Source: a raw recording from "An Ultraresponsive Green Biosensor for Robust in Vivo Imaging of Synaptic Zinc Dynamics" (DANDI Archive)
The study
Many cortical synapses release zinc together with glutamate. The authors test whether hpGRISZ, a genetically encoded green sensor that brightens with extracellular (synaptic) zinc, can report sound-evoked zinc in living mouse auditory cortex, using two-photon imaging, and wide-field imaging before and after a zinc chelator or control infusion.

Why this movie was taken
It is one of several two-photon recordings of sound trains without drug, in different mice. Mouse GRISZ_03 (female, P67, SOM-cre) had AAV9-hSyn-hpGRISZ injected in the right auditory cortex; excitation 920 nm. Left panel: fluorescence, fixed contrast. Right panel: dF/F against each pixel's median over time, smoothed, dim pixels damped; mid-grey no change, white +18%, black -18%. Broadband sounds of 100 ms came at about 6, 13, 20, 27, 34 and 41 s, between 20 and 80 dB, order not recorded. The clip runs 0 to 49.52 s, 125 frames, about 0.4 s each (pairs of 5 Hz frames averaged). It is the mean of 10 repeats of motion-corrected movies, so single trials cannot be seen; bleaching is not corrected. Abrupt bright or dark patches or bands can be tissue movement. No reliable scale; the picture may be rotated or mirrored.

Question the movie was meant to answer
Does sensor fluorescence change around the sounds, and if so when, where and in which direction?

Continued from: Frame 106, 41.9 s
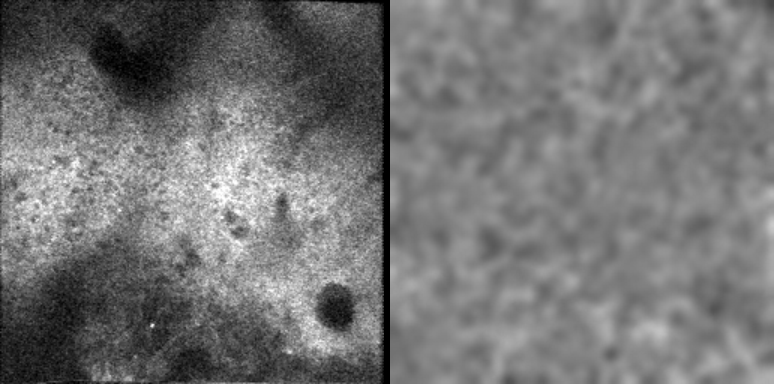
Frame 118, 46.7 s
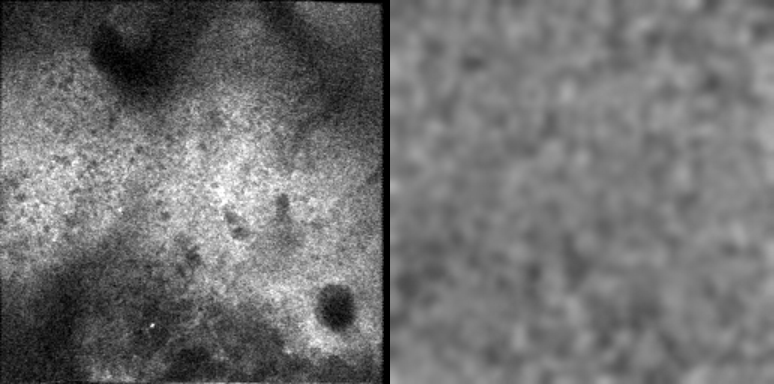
The cortex stays at rest from about 1 to 6 s after the sixth sound, with neither a delayed zinc response nor another clear movement. The well-labelled neuropil averages within about 0.2% of its median to 44.7 s, then eases to about 0.4% below it by 46.7 s. Its mottle rearranges from frame to frame instead of building or decaying in one place. The weak excess near the oval gap is gone by 42.7 s, so it was probably noise or a slight offset. The gaps hold their places and edges. By 46.7 s the vessel-shadowed tissue lies faintly and patchily below its median, as it did before any sound, so sound-evoked blood flow is not needed to explain it.

With the brain this still, movement is unlikely to hide a broad, lasting hpGRISZ rise, and averaging over the whole neuropil reveals none of even half a percent. The small late decline fits bleaching or drift. Zinc release may still occur, but be too small, sparse or quickly cleared to be seen here.

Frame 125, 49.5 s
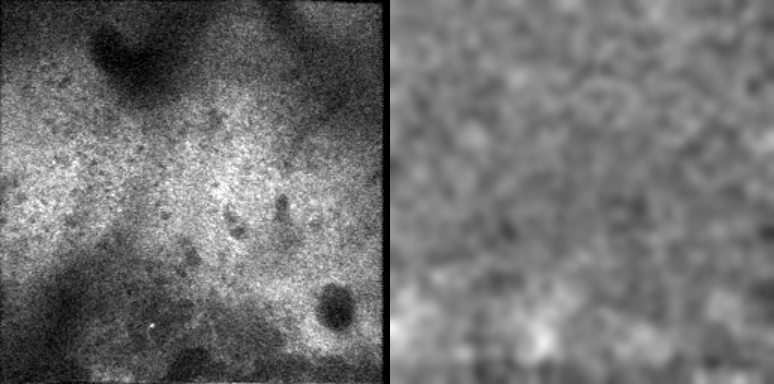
The brain probably shifts once more as the recording ends, about 8 s after the last sound, so this movement looks spontaneous. At 49.1 s the side border beyond the oval gap darkens slightly. By 49.5 s the vessel-shadowed tissue brightens in the patches seen with earlier shifts, the adjacent border dims, and the neuropil's fine grain softens, all expected from displaced tissue. The well-labelled neuropil falls to about 1.5% below its median, by about 2% except at the end farthest from the oval gap, the same pattern as after the third sound.

Before this, the faint dip in the shadowed tissue deepens to about 3% at 47.9 s, then has largely gone by 49.1 s. Slight drift or slow blood-volume change is likelier than falling zinc, since the well-labelled neuropil does not join in.

Across six sounds, movement accounts for the clearest changes. The neuropil dims by up to about 2% while the brain is displaced, with or without a sound, and hpGRISZ shows no recognisable broad rise. Synaptic zinc release is not excluded: signals of a few tenths of a percent could be missed, and averaging repeats might dilute responses that vary between them.

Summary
In auditory cortex, glutamatergic terminals containing ZnT3 can release zinc with glutamate, and neuronal hpGRISZ should brighten as that zinc reaches the cell surface. Here the sensor fills the neuropil, while vessels and probably cell bodies leave gaps and shadows. Across six sounds, the well-labelled neuropil shows no recognisable rise. It dims by about 1 to 2% whenever the brain is displaced, and drifts down by about 1% over the recording, as bleaching could do.

The clearest changes are probably brain movements, strongest along the vessel shadows. They begin near 10.0 s without a sound (held to 12.4 s), at 13.2 s with the second sound (largely reversed by 13.6 s, settled by 15.2 s), at 20.4 s around the third (largest near 22 s, settled by about 26 s), and at 27.2 s with the fourth (reversed by 27.6 s). Another precedes the fifth sound, is clear at 32.7 s and settles by 35.5 s. No clear shift accompanies the first or sixth sound; a last one appears at 49.5 s.

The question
This movie answers the question only partly. Fluorescence does change around the second, third and fourth sounds, as brightening in vessel-shadowed tissue and darkening at borders. Around the third, the neuropil also falls, by about 2% from 20.0 to 22.4 s. Falls with the same pattern come without a sound at 10.0, 32.7 and 49.5 s, together with blurred grain, so movement is likelier than falling zinc. At 22.0 s the interior of the oval vessel brightens without a change in size, whereas dilation would be expected to darken it (PMC12119086). Blood volume may still contribute.

The best tests are the first, fourth and sixth sounds. Averaged over the neuropil for about 2 s, the change is no more than about 0.2%, against a quiet-period scatter of about 0.14%. A broad, lasting rise of about half a percent should have been seen. A smaller, local or brief one would not: in a wide-field recording from another mouse, the sound-evoked rise before chelator is only about 0.5%.

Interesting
1. Sounds may trigger movements of different lengths: brief at 13.2 and 27.2 s, longer from 20.4 s. Sounds are known to evoke small body movements in mice (PMC9905016). In companion recordings the second to fourth sounds were the loudest (80, 70 and 60 dB), and abrupt changes follow at least the first two of them in most of those mice; the order here is not recorded. Confidence is moderate that movement occurs, low that sound causes it, since shifts also occur without sound. Single trials with face video, sorted by level, would test this.

2. Each larger shift has the same map: shadow margins brighten, neuropil toward the oval gap dims by 1 to 3%, and the far end hardly changes or brightens. The brain may tilt or move in depth along a preferred path, as running can shift the focal plane by micrometres (PMC7318612). Steep brightness gradients could equally make any shift conspicuous. Confidence is moderate. A zinc-insensitive red reference and rapid depth stacks would measure direction and depth.

3. Vessel-shadowed tissue dips by 1 to 2% during quiet periods, as at 29.2 s, and by about 3% at 47.9 s before recovering, while the neuropil does not follow. Spontaneous changes in vessel diameter or blood volume could cause this, but so could drift or a median raised by movement. Confidence is low. A fluorescent plasma label, imaged in silence with the reference, could separate these.

